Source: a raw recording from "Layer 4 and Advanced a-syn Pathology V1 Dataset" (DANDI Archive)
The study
Alpha-synuclein preformed fibrils, which seed Lewy-like aggregates, were injected into mouse primary visual cortex (V1), and neuronal calcium was imaged there in vivo: layer 4 at 3-6 months, and another mouse line at 11-13 months.

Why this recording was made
It is one of many runs following V1 activity across mice and ages; nobody chose it for what it shows, and it may be uneventful. It is a spontaneous activity run in live Scnn1a-Cre:GCaMP8s mouse 1273, 3 months after injection; whether it received fibrils or was a control is not stated. Two-photon imaging, one plane. GCaMP8s, mainly in layer 4 excitatory neurons, brightens when they fire; it does not label aggregates. Left: fluorescence, fixed contrast. Right: same field, dF/F against each pixel's 30th percentile in this clip, 0% (black) to +71% (white); fine speckle is noise, embossed edges are tissue motion. The clip is 150 frames, 0-59.6 s, 0.4 s apart, each averaging 4 raw frames taken at 10 Hz (1756-2355 of 3000), so brief events are blurred. Frames are rigidly aligned, smoothed and downsized; bleaching is uncorrected. No spatial scale; orientation may be rotated or mirrored.

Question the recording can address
Which cells, if any, change in calcium signal without a stated visual stimulus, when, where, and how are such changes related between cells?

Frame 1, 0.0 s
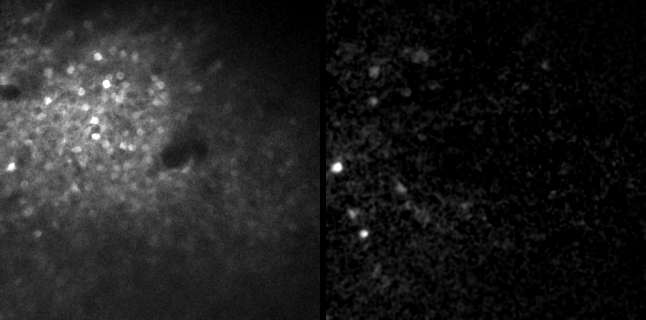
Excitatory neurons, mainly in layer 4 of mouse primary visual cortex, are being watched with no stated visual stimulus. In healthy cortex these cells receive visual thalamic input and excite one another and the upper layers, while local inhibition keeps firing sparse. Spikes let calcium into the soma, where GCaMP8s binds it and brightens; the signal rises fast and decays more slowly, so it reports recent firing rather than single spikes. The run asks which cells fire spontaneously and whether they do so together. In fibril-injected mice, aggregates could alter this balance, but this animal's treatment is unknown and GCaMP8s does not show aggregates.

At the start the network is mostly quiet. Two somata, one at the edge of the labelled patch and one a short way beyond it, stand far above their own baselines, so both have probably just fired; a few others are weakly raised. Several of the brightest somata in the dense patch barely appear in dF/F, so their brightness is close to their usual level, from strong expression or persistently high calcium. The dark, unlabelled gaps are probably blood vessels. The area beyond the larger gap shows few distinct somata and no clear activity; weak labelling or poor focus there could hide firing.

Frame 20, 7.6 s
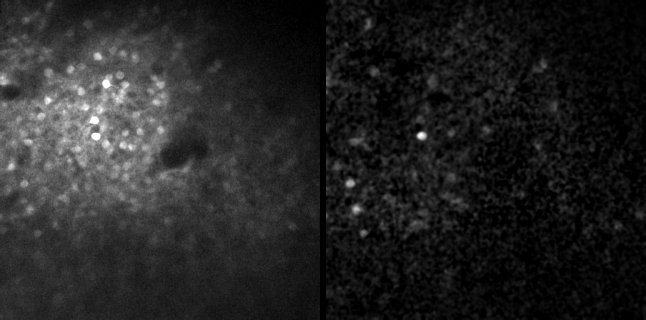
Activity passes from one small set of neurons to another rather than recruiting the whole patch. The edge soma and the cell beyond it behave as a pair: both sag slightly to 3.2 s, brighten again at 3.6 s, stay high to 4.8 s and then decline over the same few seconds, the edge cell nearly to baseline by 7.6 s. GCaMP8s halves its signal about 0.2 s after a spike in mouse brain (PMC10060165), so both cells probably kept firing, and their matched course favours shared or mutual drive.

Two upper somata brighten in the same 0.4 s step at 3.6 s. They stay raised to 4.8 s, when the field around them has already fallen below its baseline, so they probably fired a short burst with the pair. The faint field-wide signal at 4.0 s is different: it also reaches the weakly labelled margin and is probably largely optical.

As the pair declines, one of the bright central somata climbs from 4.4 to 6.0 s and holds through 7.6 s, probably through repeated spiking; its high resting brightness did not prevent a further rise. Two neighbours of the pair join separately, one from about 4.8 s and the other abruptly by 7.6 s, so they were not driven in step.

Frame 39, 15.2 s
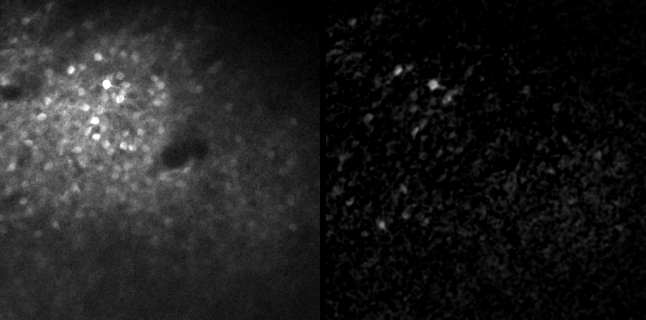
Several scattered neurons fire together around 10 s, joining the central cell, which is still active. An upper patch soma and three cells in the sparse zone beside and beyond the larger gap all begin to rise at 9.6 s, within one 0.4 s step, and peak between 10.0 and 10.8 s. The sparse zone therefore holds responsive cells that had simply been quiet. Another patch soma below the central one follows at 10.0 to 11.2 s. The shared onset across such distances favours a common input, and focal drift cannot explain such selective bright somata.

The cells then part. The upper soma has lost about half its rise by 11.2 s while two of the sparse-zone cells are still near their peaks. All of them, and the central cell, fade over one to three seconds rather than within a few tenths, slower than the indicator's own decay, so firing probably tapers off instead of stopping at once.

The faint rise of neuropil at 10.0 s and its fall at 14.0 to 14.4 s occur in about the same proportion in the nearly unlabelled margin, so neither is good evidence for a change in network state. By 15.2 s somata look streaked, indicating tissue motion, so the new upper signals do not yet clearly report firing.

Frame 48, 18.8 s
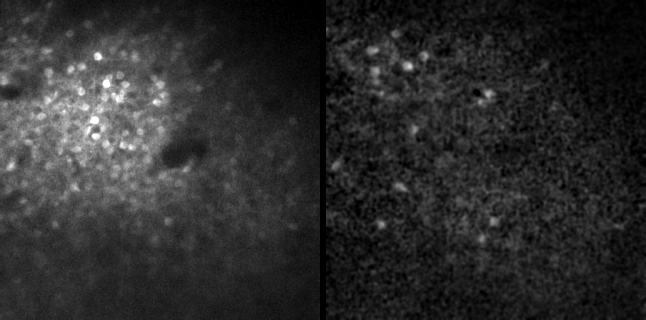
Small, scattered groups of neurons keep firing, for different lengths of time. Two upper-patch somata raised at 15.2 s, one of them among the patch's brightest, still stand out as compact cells at 16.0 s, so they were probably active despite the motion. Both fade over the next second or so, while an immediate neighbour of one brightens at 16.4 s and stays raised through 18.8 s, weaker from 18.4 s, probably by repeated spiking. This neighbour is the upper soma that fired at 10 s. One of its sparse-zone partners from that event, just beyond the patch edge, brightens with it from 16.4 to 17.2 s and then fades sooner, so the same two distant cells are recruited together again, perhaps by a common input.

Two lower-patch cells also stay raised, and a soma at the far patch margin peaks near 18.0 s. These separate time courses suggest uneven local recruitment rather than one shared burst.

The whole-field dip at 16.0 s reverses within 0.4 s and includes the nearly unlabelled margin, so it is probably motion or altered light collection. The cluster of upper somata at 18.8 s comes with a similar field-wide rise, and a dark spot beside the far-margin soma suggests displacement, so coordinated firing there remains uncertain.

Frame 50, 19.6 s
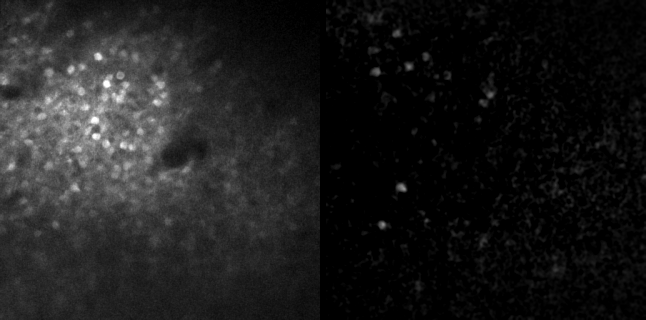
A small set of neurons stays active as the signal around them collapses, so part of the upper cluster at 18.8 s now looks like real firing. Four upper-patch somata and the two lower-patch cells remain compact and above baseline at 19.2 and 19.6 s, while a field-wide rise alone would have faded with the background. The uppermost of them peaks at 19.2 s and is already weaker by 19.6 s, suggesting a short burst. The lower pair hold steady, probably through continued spiking. Two cells in the sparse zone fade within 0.4 to 0.8 s, so any activity there was brief.

The neuropil drops below baseline across the patch by 19.6 s, more than in the sparse zone. Reduced activity in axons and dendrites could do this, but a focal shift is at least as likely: several somata now show ring-like outlines. Beside the far-margin soma, the dark spot is gone and the signal is broken up, so firing there remains unproven.

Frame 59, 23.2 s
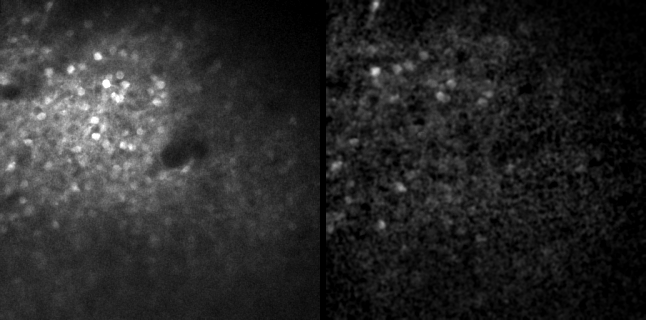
One upper-patch neuron now dominates while its three active neighbours fall silent, so the small group seen at 19.6 s was not a lasting assembly. Relative to its surroundings this soma climbs from 20.0 s to a peak at 21.2 s, stays high to 22.4 s and has lost less than half of its peak by 23.2 s. Such a plateau outlasts a single GCaMP8s transient, so the cell probably kept spiking. The lower pair remain raised, though generally weaker, which extends their bout to several seconds; persistent local drive or their own excitability could sustain it.

A distant sparse-zone neuron brightens by 20.8 s, holds to 21.6 s and fades by 23.2 s. It overlaps the upper cell in time but follows a different course, so shared drive is not established.

At 23.2 s, several upper-patch somata and one near the patch margin rise modestly with the surrounding neuropil. Renewed network input is possible, but the weakly labelled margin brightens too and the larger vessel gap has changed outline, so light collection or a focal shift may account for much of this.

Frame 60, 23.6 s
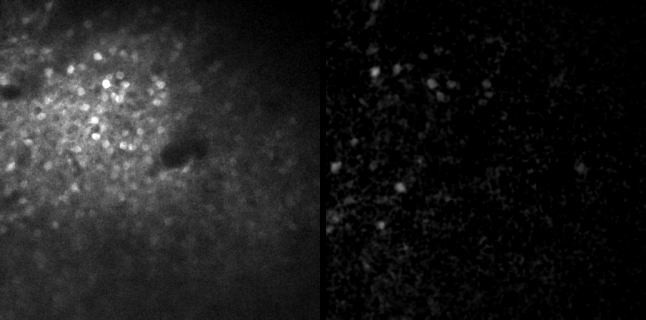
A few neurons still carry raised calcium after the signal around them collapses, so part of the modest upper-patch rise at 23.2 s probably was firing. The dominant upper soma, one close neighbour, a small central group and several cells near the patch edge remain compact and above baseline, as do the lower pair, now in their fifth second or longer. The dominant cell is dimmer, but its surroundings fell too, so this is not clear evidence that it has stopped spiking.

One of the patch's brightest somata now stands out beside a fading neighbour. It may have just fired, but a small shift in depth could also brighten one cell and dim the next.

The neuropil drop probably does not mark network silence: it takes only 0.4 s and dims the patch, the sparse zone and the nearly unlabelled margin by a similar 8 to 10%, which favours a change in light collection, perhaps with a small focal shift that opens the new dark gaps within the patch.

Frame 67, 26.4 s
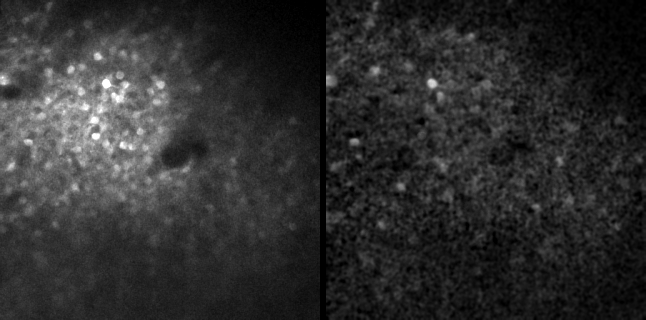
Activity shifts again within the patch, as one long bout winds down while a central neuron strengthens. The lower pair stay well above baseline to about 24.8 s, then weaken by 26.0 s, so the drive that sustained them for more than seven seconds is probably waning. The formerly dominant upper soma remains only modestly raised.

The bright central soma that stood out at 23.6 s stays raised throughout and climbs from 26.0 to 26.4 s, most likely through renewed spiking. This persistence makes the earlier depth-shift explanation less likely, though its neighbour fades over the same period. A small soma at the side of the patch also strengthens by 25.6 s and holds, while an upper cell near the patch edge rises only briefly at 24.8 s.

The neuropil rises at 24.0 s, falls by 24.8 s and rises again at 26.4 s, including in the sparse zone. Shared input is possible, but these swings do not match the somata's separate courses, and motion or light collection could cause them.

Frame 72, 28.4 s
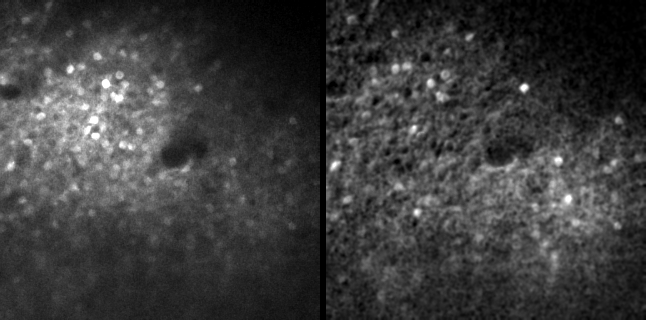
Activity moves out of the patch into the sparse zone, where several neurons fire within about a second. A soma just outside the patch rises sharply at 27.6 s and stays near peak through 28.4 s, probably from several spikes; it is the same cell that fired near 10 and 17 s. By 28.4 s, two neurons beyond the larger gap jump well above their weak signals at 28.0 s, in one 0.4 s step that fits a fresh burst.

The neuropil around those two brightens with them, after a faint local rise from 27.6 s. Unlike the earlier field-wide swings, this rise is strongest there, about 36% against 20% in the patch, and leaves the upper margin dark, so shared input to local dendrites and axons is possible. Embossed edges from 27.2 s show tissue motion, and quiet somata in that zone brighten by the same fraction as the neuropil, so part of the diffuse rise could be displacement or a local change in light.

Within the patch, the central soma falls from its 26.4 s peak but stays raised, so its firing probably slowed rather than stopped. A lower-margin cell brightens by 28.0 s and holds, extending recruitment beyond the sparse zone.

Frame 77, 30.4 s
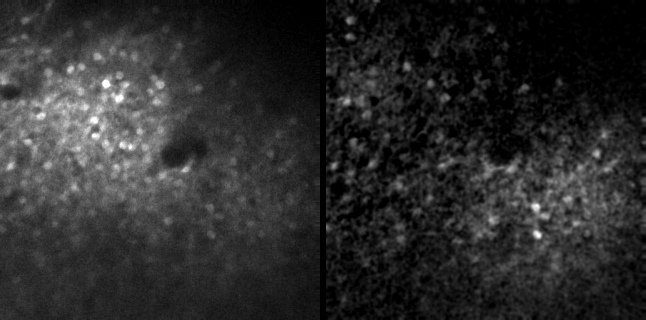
Activity stays in the sparse zone but passes to different neurons, while the patch grows quieter. Of the two cells that fired beyond the larger gap, one fades within 0.4 s and the other lasts to 29.6 s before weakening. As they decline, a neighbouring pair takes over: one soma emerges by 29.2 s and the second stands out by 29.6 s, and both are still raised at 30.4 s, probably from several spikes each. The soma just outside the patch declines from 28.8 to 30.0 s, more slowly than the indicator alone would, so its firing probably tapers off.

The area around the sparse-zone cells stays about 35 to 40% above baseline to 30.0 s while the patch falls from about 20% to 11%. Sustained local input could do this, but somata that are not standing out brighten by the same fraction as the neuropil, so a tilt in the focal plane or a local change in light is as likely. The turn-taking of compact cells is the firmer sign of activity here. A small upper-patch group remains raised to 29.6 s and then weakens, but the background collapses with it, so synchronous silencing is not established. The lower-margin cell fades by 29.2 s, so its firing was brief.

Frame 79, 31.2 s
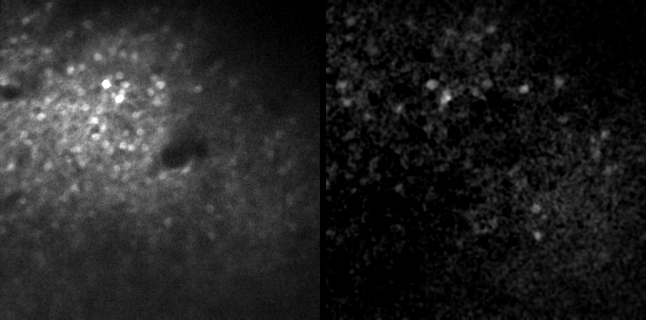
The sparse-zone bout is ending while two central patch neurons probably begin to fire. Of the pair beyond the larger gap, one soma is already weaker at 30.8 s while the other holds its peak, so their firing was not tightly matched. A more distant sparse-zone cell brightens at 30.8 s and fades by 31.2 s, consistent with a brief burst.

By 31.2 s two of the patch's brightest somata rise together against falling surroundings, so a general brightening does not explain them. They may share input, but a small depth change could also bring both into better focus. A cell at the patch edge stays raised throughout.

The sparse-zone neuropil collapses within 0.4 s, along with the lower, weakly labelled margin, while the upper patch brightens slightly. Loss of shared input is possible, but this pattern and the changed outline of the smaller vessel gap favour a focal tilt. That weakens the earlier case for sustained local input, and the pair's decline may be partly optical.

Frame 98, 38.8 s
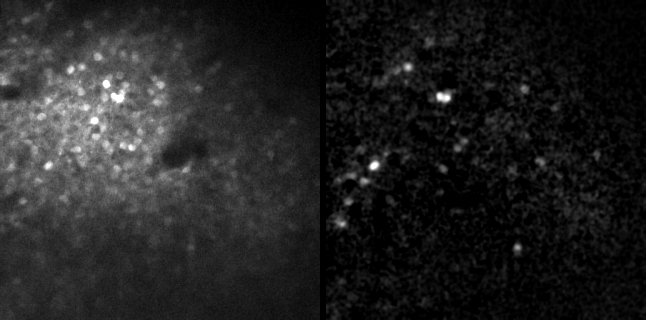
A small, scattered ensemble fires in the most intense bout so far, though its members start over about two to three seconds rather than all at once. One central soma, the stronger of the two that rose at 31.2 s, peaks near 32.0 s, sinks by 34.0 s and jumps again at 34.4 to 34.8 s. A lower-patch cell and an upper-patch cell join at 34.8 s and strengthen by 36.0 s, when the central cell's immediate neighbour and a neuron beyond the larger gap also light up. The upper cell is the one active near 10 and 17 s, but this time its earlier partner beyond the patch edge stays quiet. The patch cells remain raised at 38.8 s, probably through repeated spiking. The cell beyond the gap fades over the last two seconds, while an outer sparse-zone neuron peaks at 37.2 to 38.0 s and is still well above its surroundings at the end.

The near-blackout from 32.0 to 34.4 s dims patch, vessels and weakly labelled margin alike, by up to about 20%, so it is optical; the central soma fired through it. The diffuse rises near 36 to 38 s also reach the margin in similar proportion, so they are weak evidence for shared input. Many patch somata now sit below their own usual level. Reduced firing could do this, but a slow shift in depth is a strong alternative.

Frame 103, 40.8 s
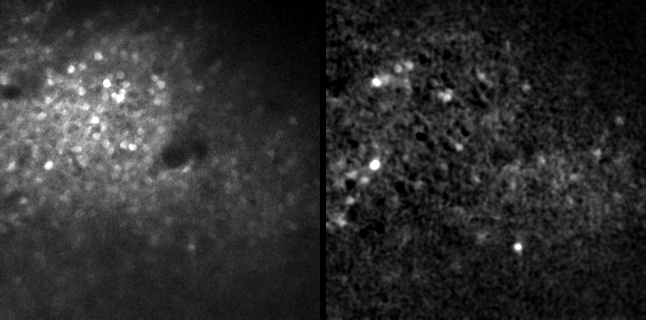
One neuron keeps the bout going as its partners wind down and a new upper-patch cell joins. The lower-patch soma stays near its peak throughout, now over four seconds after its strong rise, so it is probably still spiking. The central pair fades from about 38.8 s, one cell almost to its surroundings by 40.4 s while the other remains more than a third above them; a fade lasting over a second is too slow for indicator decay alone, so their firing probably tapers. A third adjoining soma is modestly raised around 40.0 s. These cells end separately, as they began, so no single shared input set the length of their bouts.

The upper-patch soma jumps at 40.4 s and is brighter still at 40.8 s, probably a fresh burst. Far outside the patch, an isolated neuron that had dimmed by 40.0 s brightens again over the same two frames, almost doubling its signal. The timing allows common drive but does not prove it.

The diffuse signal reaches the sparse zone most clearly by 40.8 s, at about 18% against 13% in the patch and 10% in the weakly labelled margin, so much of it is field-wide and probably optical. Several patch somata remain below their usual level, and embossing at 40.8 s shows that motion contributes.

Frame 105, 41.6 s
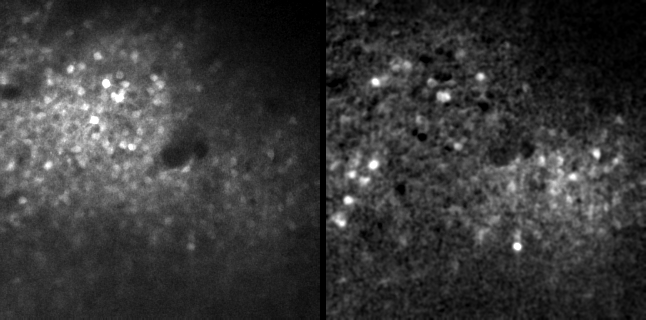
Activity now spreads to the sparse zone, where neuropil and several somata brighten together while the patch bout begins to fade. The neuropil beyond the larger gap rises sharply by 41.2 s and stays raised at 41.6 s. Two neurons within it stand out as compact cells and hold, probably from fresh spikes, with weaker neighbours around them. Shared input to local axons and dendrites is plausible, as around 28 s, and this time the patch neuropil does not fall in opposition. The gap's smaller lobe becomes more sharply separated by 41.6 s, however, so a depth shift probably adds to the diffuse rise.

The isolated neuron beyond the patch stays near its peak, suggesting continued spiking. In the patch, the recently recruited upper soma and the long-active lower soma both weaken by 41.6 s, while a small group around the lower one strengthens. The central pair brightens modestly rather than continuing to fade, so some renewed firing is possible there.

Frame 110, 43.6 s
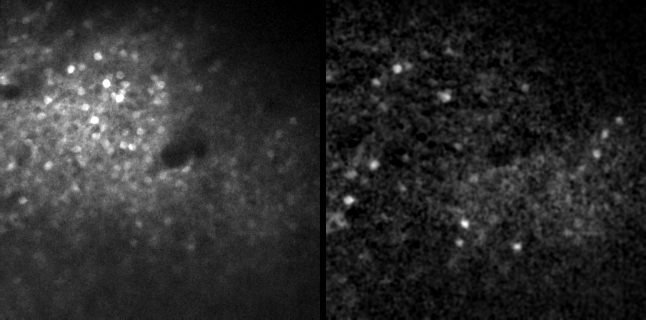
Activity shifts again: the lower-patch group winds down while two neurons between it and the isolated outer cell begin to fire. Within the group, two smaller somata fade first. The brightest cell stays near its peak to 42.8 s and then drops, and one neighbour still stands well above baseline at 43.6 s. Neighbours recruited together thus stop separately, as in the previous bout.

The two new cells stand out at 43.2 s. By 43.6 s one is brighter and the other weaker although the background has fallen, so both probably fired, for different lengths of time. An upper-patch soma also rises sharply at 43.2 s and holds. The isolated neuron stays high almost throughout, which fits repeated spiking.

Sparse-zone neuropil stays raised to 43.2 s, while most of the somata embedded in it lose contrast and a row of outer cells remains compact. Sustained input without much local firing is possible, but a bright rim along the vessel gap points to displacement. The collapse at 43.6 s reaches the weakly labelled margin within 0.4 s, so it is probably largely optical.

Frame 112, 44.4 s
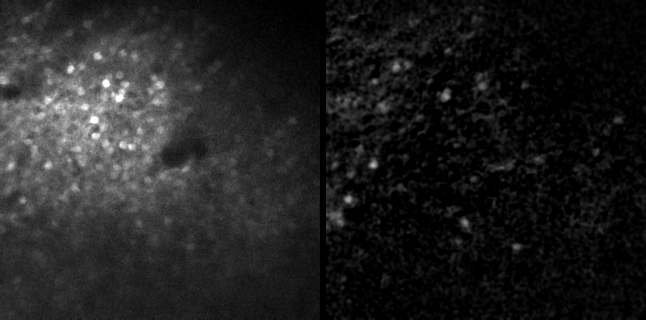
The bout outside the patch is ending, while a few patch neurons outlast it. The two lower cells that began firing at 43.2 s and the isolated neuron beyond them all dim at 44.0 s, most steeply in the first 0.4 s, and are only modestly raised by 44.4 s. Slowing or stopped spiking, followed by calcium clearance, would explain this. The row of outer sparse-zone cells fades too. Because their neuropil collapses at the same time, though, part of this shared decline is probably optical, so it does not show that the cells stopped firing together.

In the patch, two lower-left somata and one central soma stay well above baseline against these darker surroundings, probably through continued or very recent firing. The upper-patch soma raised at 43.2 s is fading. A cell near the patch edge stands out at 44.0 s, but by 44.4 s it is smeared within streaked tissue. That embossing, with a bright rim below the vessel gap, shows renewed motion, so neither its firing nor the faint upper-left neuropil rise is secure.

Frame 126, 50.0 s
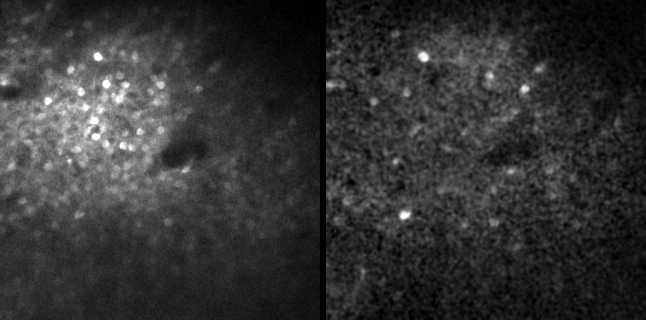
Activity is handed from the lower-left and central patch cells to a new lower-margin neuron, and then to several upper cells. One lower-left soma fires again before it stops: it climbs from 44.4 s to a second peak at 45.2 s, even though the near-blackout at 45.2 to 46.0 s dims the whole field, including the weakly labelled margin, and is therefore probably optical. It has nearly faded by 47.2 s, along with the central soma, while the other lower-left cell stays raised until about 49.2 s. Again, neighbours active together stop separately.

The lower-margin soma is absent or very faint at 46.4 s, bright at 47.2 s and brighter still at 50.0 s, too long for one GCaMP8s transient, so it probably keeps spiking. Two adjoining somata toward the patch edge peak near 48.0 s. The cell just beyond the edge, last strongly active near 28 s, reappears at 48.4 s and an upper-patch soma joins by 49.2 s; both are strongly raised by 50.0 s, fitting fresh firing.

The diffuse signal rises with them at 50.0 s, most in the upper patch, about 21%, but also by about 15% in the nearly unlabelled margin, so most of it is probably optical and only a small part could be shared input.

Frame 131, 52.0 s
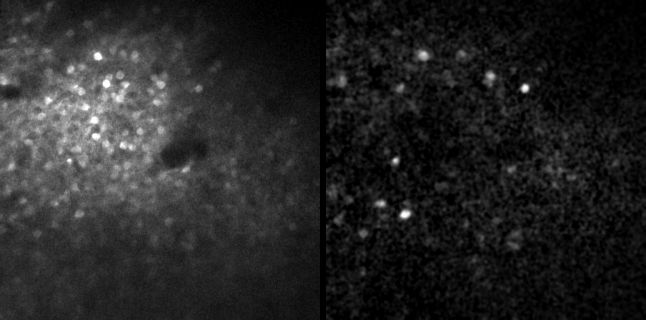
A small, separated set of neurons stays active while the tissue around it darkens, and its members again follow their own courses. The lower-margin soma reaches its highest level at 52.0 s, about five seconds after it appeared, so repeated spiking is still the likeliest explanation. The cell just beyond the patch edge also holds to 52.0 s, turning what looked like a fresh burst into a sustained bout. The upper-patch soma that rose with it dims along with the field but stays about a third above its own surroundings throughout, so it probably keeps firing too. A second upper soma strengthens by 50.8 s and stays raised.

A close neighbour of the lower-margin cell emerges around 50.8 s, clearer by 51.6 s, and holds. It may share local input with that cell, but joins it seconds late.

Neuropil falls by 50.8 s, rebounds at 51.2 s with streaked texture, then collapses. Such rapid swings favour motion or light collection, further weakening the case for shared input at 50.0 s.

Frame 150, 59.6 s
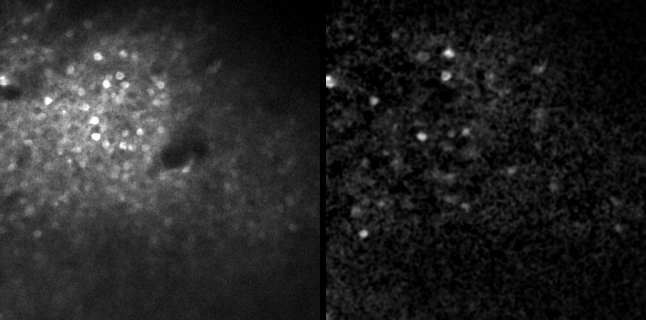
The run ends as most of it went, with one small set of neurons giving way to another. The two long-active cells stop differently. The lower-margin soma declines from 52.4 s and is near baseline by 56.0 s, far slower than the indicator's own decay, so its firing probably tapers. The cell just beyond the patch edge is still raised at 53.6 s and loses most of its remaining signal in 0.4 s, as expected if spiking simply stops. The bright upper soma instead climbs to 54.4 s, probably through further spiking, then declines over seconds. Two adjoining lower-left cells are raised only briefly, the first leading at 53.2 s.

A bright central soma rises to a plateau by 56.4 s and is highest at 59.6 s, while another cell peaks early and fades. A neighbour of the upper soma and a side cell also strengthen by the end. So does the neuron beyond the patch edge that was active at the opening, from 58.4 s, this time without its early partner. Their staggered onsets favour individual drive over a single shared burst. A soma by the smaller vessel gap rises too, though motion there could contribute.

Over the minute, spontaneous firing stays sparse and overlapping, without recruiting the whole patch; this alone cannot reveal the animal's treatment.

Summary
Layer 4 excitatory neurons combine thalamic and local input, while inhibition normally keeps their firing sparse; GCaMP8s reports recent spiking through somatic calcium. Over 60 s, activity passed among small, overlapping sets of cells and never recruited the whole patch. Two cells at and beyond the patch edge began high, rose again together at 3.6 s with two upper somata, and declined together from about 5 s. One upper patch soma and three sparse-zone cells began within one 0.4 s step at 9.6 s. An upper soma dominated at 21-22 s, and a lower pair stayed raised for over seven seconds, to about 25 s. Sparse-zone neurons took turns from 27.6 to 31 s. The most intense patch bout, at 34-40 s, built up cell by cell; an outer neuron joined from about 37 s, peaked at 41.2 s and lasted to about 44 s. A lower-margin neuron stayed active from 47 to about 54 s, and a bright central soma held a plateau from 56.4 s to the end. Multi-second plateaus and slow fades probably reflect repeated, tapering spiking, because GCaMP8s halves in about 0.2 s in mouse brain (PMC10060165). Most field-wide swings, including near-blackouts at 32-34 and 45-46 s, were optical: patch and weakly labelled margin changed in similar proportion.

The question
Partly. Individual neurons clearly change without a stated stimulus: compact somata stand out in different sets at 0.0, 10.0, 23.2, 30.4, 43.6 and 59.6 s, in both the patch and the sparse zone. Their relations are less certain. Shared onsets at 3.6 and 9.6 s favour common input, but the cells recruited at 9.6 s faded separately, and later bouts at 34-37 and 56-59.6 s had staggered onsets. Across cells, sharp onsets clustered only weakly beyond chance, and the result depended on how large a rise was counted. Diffuse brightening of the sparse zone at 28-31 and 41-43 s is confounded by motion, focal tilt or local light, and a slow depth shift may colour 34-44 s. Brief events are blurred, and the movie cannot show what drives the cells or the animal's treatment.

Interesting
1. Neighbours active together stopped separately (38-44 s, 45-49 s), and one lower-left cell fired again at 45 s as others faded. Local drive, inhibition or excitability may set each bout's length. I am fairly sure of the pattern, not the cause. Test: infer spikes from unaveraged data across the full run, then record membrane potential from neighbouring pairs.

2. The sparse zone brightened by 35-40% in two episodes (28-30 and 41-43 s) with nearly the same spatial pattern, unlike other swings. This could be regional input, but somata and neuropil there rose by the same fraction, as a recurring focal tilt or local light change would do. Confidence in an input is low. Test: volumetric imaging with a calcium-insensitive reference label, comparing correlations within and between zones.

3. Cells recur with changing partners. An upper patch soma and a distant cell just beyond the patch edge were active together near 10, 17 and 28 s, then separately near 37 and 50 s. The two edge cells active together at the opening also parted, since only one fired again at the end. Recurrence is fairly secure; stable partnership is not, as these pairs were picked after viewing. Test: compare event rates and partners with shuffled data across sessions, alongside running and pupil size.

